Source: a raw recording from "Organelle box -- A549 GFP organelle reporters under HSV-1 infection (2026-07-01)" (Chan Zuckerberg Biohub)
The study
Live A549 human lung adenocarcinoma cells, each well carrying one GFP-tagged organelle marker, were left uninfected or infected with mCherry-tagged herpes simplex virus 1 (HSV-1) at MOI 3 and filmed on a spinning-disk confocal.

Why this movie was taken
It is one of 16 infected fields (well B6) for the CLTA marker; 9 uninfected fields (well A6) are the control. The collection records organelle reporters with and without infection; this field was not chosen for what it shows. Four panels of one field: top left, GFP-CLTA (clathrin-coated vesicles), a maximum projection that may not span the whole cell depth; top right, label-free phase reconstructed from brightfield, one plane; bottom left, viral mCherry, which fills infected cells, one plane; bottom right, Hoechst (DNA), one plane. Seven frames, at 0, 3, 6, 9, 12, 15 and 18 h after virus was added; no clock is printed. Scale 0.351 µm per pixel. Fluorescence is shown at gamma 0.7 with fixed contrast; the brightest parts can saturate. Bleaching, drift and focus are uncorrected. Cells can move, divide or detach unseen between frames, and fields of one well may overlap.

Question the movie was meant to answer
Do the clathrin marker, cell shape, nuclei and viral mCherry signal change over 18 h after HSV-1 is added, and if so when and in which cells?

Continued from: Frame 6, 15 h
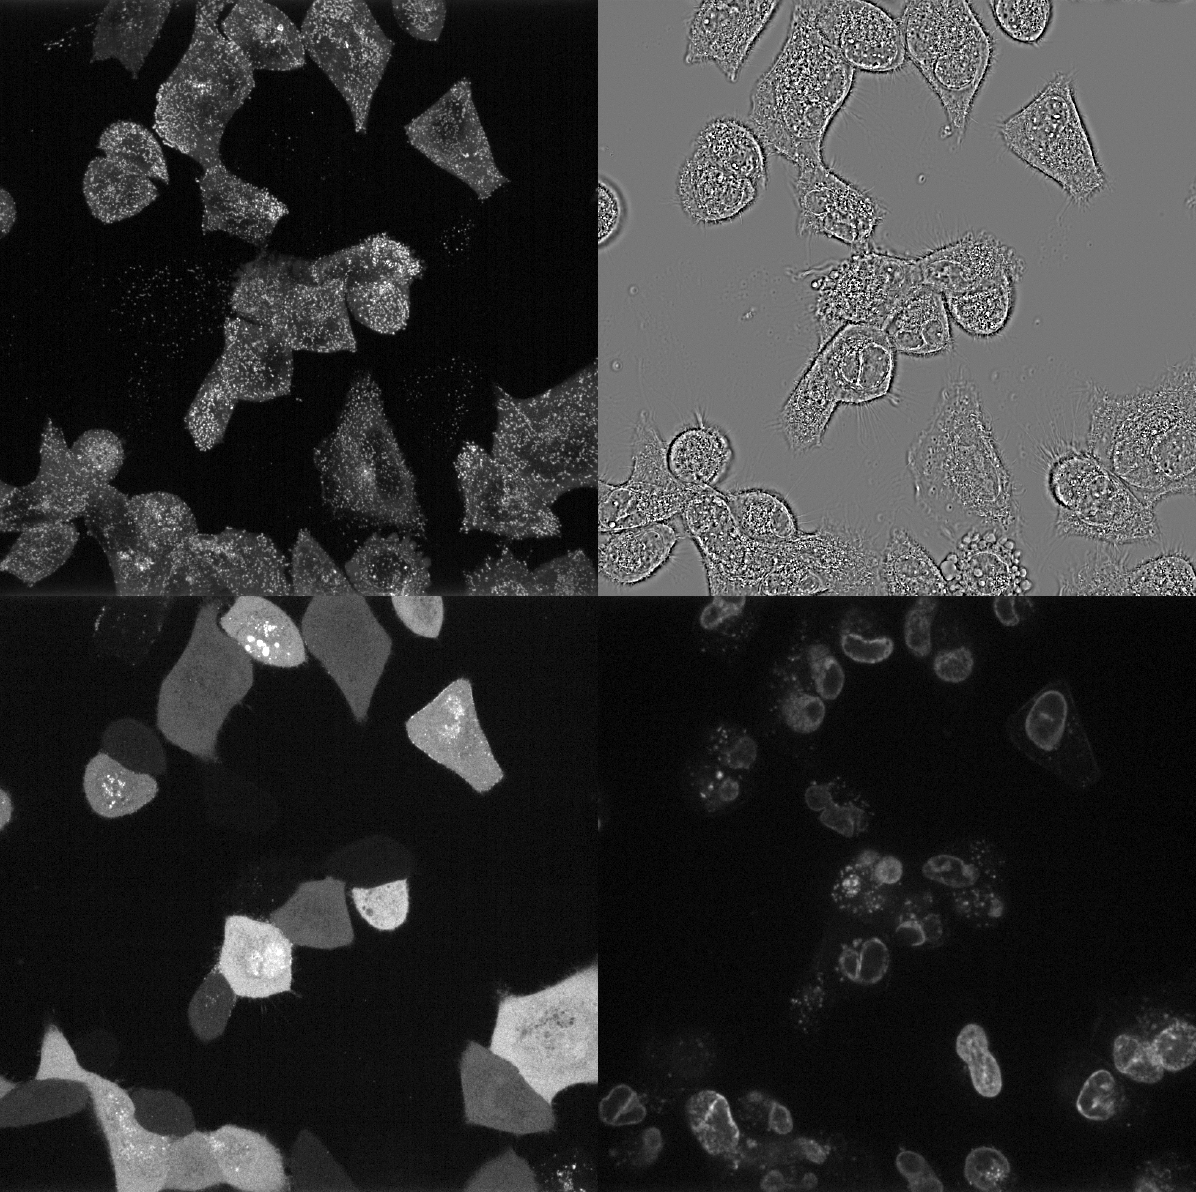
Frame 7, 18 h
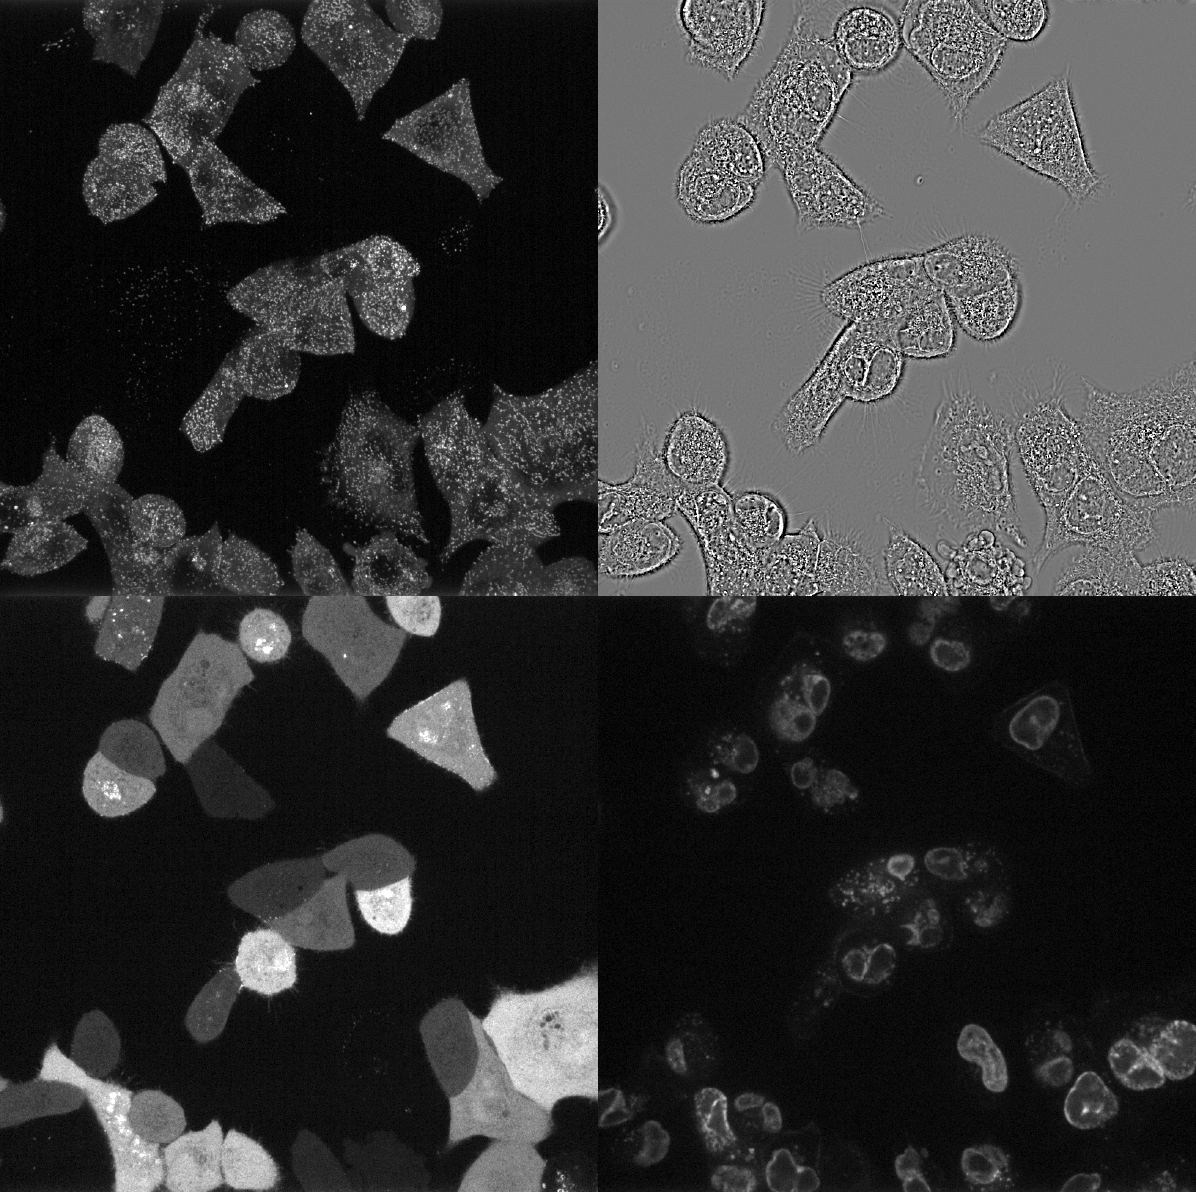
Infection has now reached nearly every cell, and the newest positives are the slowest ones. The multinucleate cell, re-spread and smooth-edged, finally fills with mCherry, so it was infectable, and its repeated contractions began long before detectable expression. Its neighbour and the left-hand pair's partner also rise. Secondary spread is possible at this time, but delayed first infections would look the same.

The upper-left cell, nearly negative at 15 h, is now clearly positive with bright puncta, so a late-infected replacement fits better than the leakage I considered.

Shape still varies among strong expressers: the brightest island cell and the top cell round up on retraction fibres, while the isolated cell stays angular. Its granules remain over the nucleus, and puncta dot its edge, perhaps virus leaving or bound at the surface.

The spread cell still lacks diffuse mCherry, showing only faint specks, and keeps a filled, now bean-shaped nucleus, whereas many positives have rim-bright nuclei. CLTA puncta persist in both, so coats outlast nuclear remodelling, though trafficking itself is untested.

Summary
HSV-1 enters cells, expresses its genes and replicates in the nucleus, then uses host membranes to envelop particles. Clathrin meanwhile supports endocytosis and Golgi-endosome sorting. At 0 to 3 h these cells have CLTA puncta, many juxtanuclear pools and no clear viral mCherry. By 6 h two cells are faintly positive and about three more are at the detection limit, while many apparently negative cells contract and the island opens.

Viral expression reaches more cells at 9 h, rises steeply by 12 h, and is nearly field-wide at 18 h. The uneven onset fits unsynchronised first infections, possibly with late secondary spread. Two nuclei have probable replication-associated clearing at 9 h, and rim-bright nuclei become common from 12 h, consistent with replication compartments displacing chromatin. Two pairs of neighbours probably fuse, by 9 h and 12 h. From 12 h some positive nuclei contain mCherry bodies, possibly capsid assembly sites, while other granules lie outside nuclei. CLTA puncta survive in strong expressers, but distinct juxtanuclear pools become scarce from 6 to 9 h.

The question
The movie answers most of this. Viral expression is first clear at 6 h in two cells, then unevenly in nearly all by 18 h; two uninfected fields stay at background. Nuclear change is probable, starting in two cells at 9 h and more general at 12 to 18 h, although lobed nuclei existed at 0 h and Hoechst samples one plane. Shape changes strongly from 6 h, often before detectable mCherry: cells cover 70% of this field at 3 h, 61% at 6 h and about 41% from 12 h, whereas the uninfected fields fill to at least 97% and still show mitoses. Contraction is therefore associated with infection, although one well per condition cannot exclude well differences. CLTA puncta persist throughout. Compact juxtanuclear pools fall from about a dozen to almost none by 9 h while the uninfected fields keep theirs, so bleaching is unlikely; Golgi dispersal is plausible, but cell thickening could mask some. Endocytosis itself was not measured.

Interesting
1. One spread cell lacks diffuse mCherry even at 18 h and keeps a chromatin-filled nucleus. It may have escaped infection, silenced the genome or started late. The observation is strong, the cause unknown. Viral genome FISH, ICP4 staining and longer imaging would separate these.

2. CLTA puncta remain on the substrate after cells retract. One patch outside the island was present at 0 h and lasts to 18 h, so infection is not required to make them. They may be clathrin plaques of αvβ5 adhesions left in membrane remnants, a moderately confident guess; in other cells αvβ5 retraction fibres carry little of the clathrin adaptor AP2 (PMC10920918), so plaques fit better than fibres alone. Integrin αvβ5 and membrane staining, with correlative electron microscopy, would test it.

3. Rounding can reverse during infection. The isolated cell retracts by 3 h, is round and positive at 6 h, yet is angular again by 12 h. Identity is likely but not certain at 3 h sampling. Faster imaging with actin and focal-adhesion markers would distinguish temporary adhesion loss from altered contractility.

4. Infected cells probably fuse with negative or weakly positive neighbours. In two pairs, cells with different or undetectable mCherry become one outline with both sets of nuclei and even mCherry 3 h later. Some late positives could thus gain signal by merging. A membrane marker and minute-scale imaging would test it.

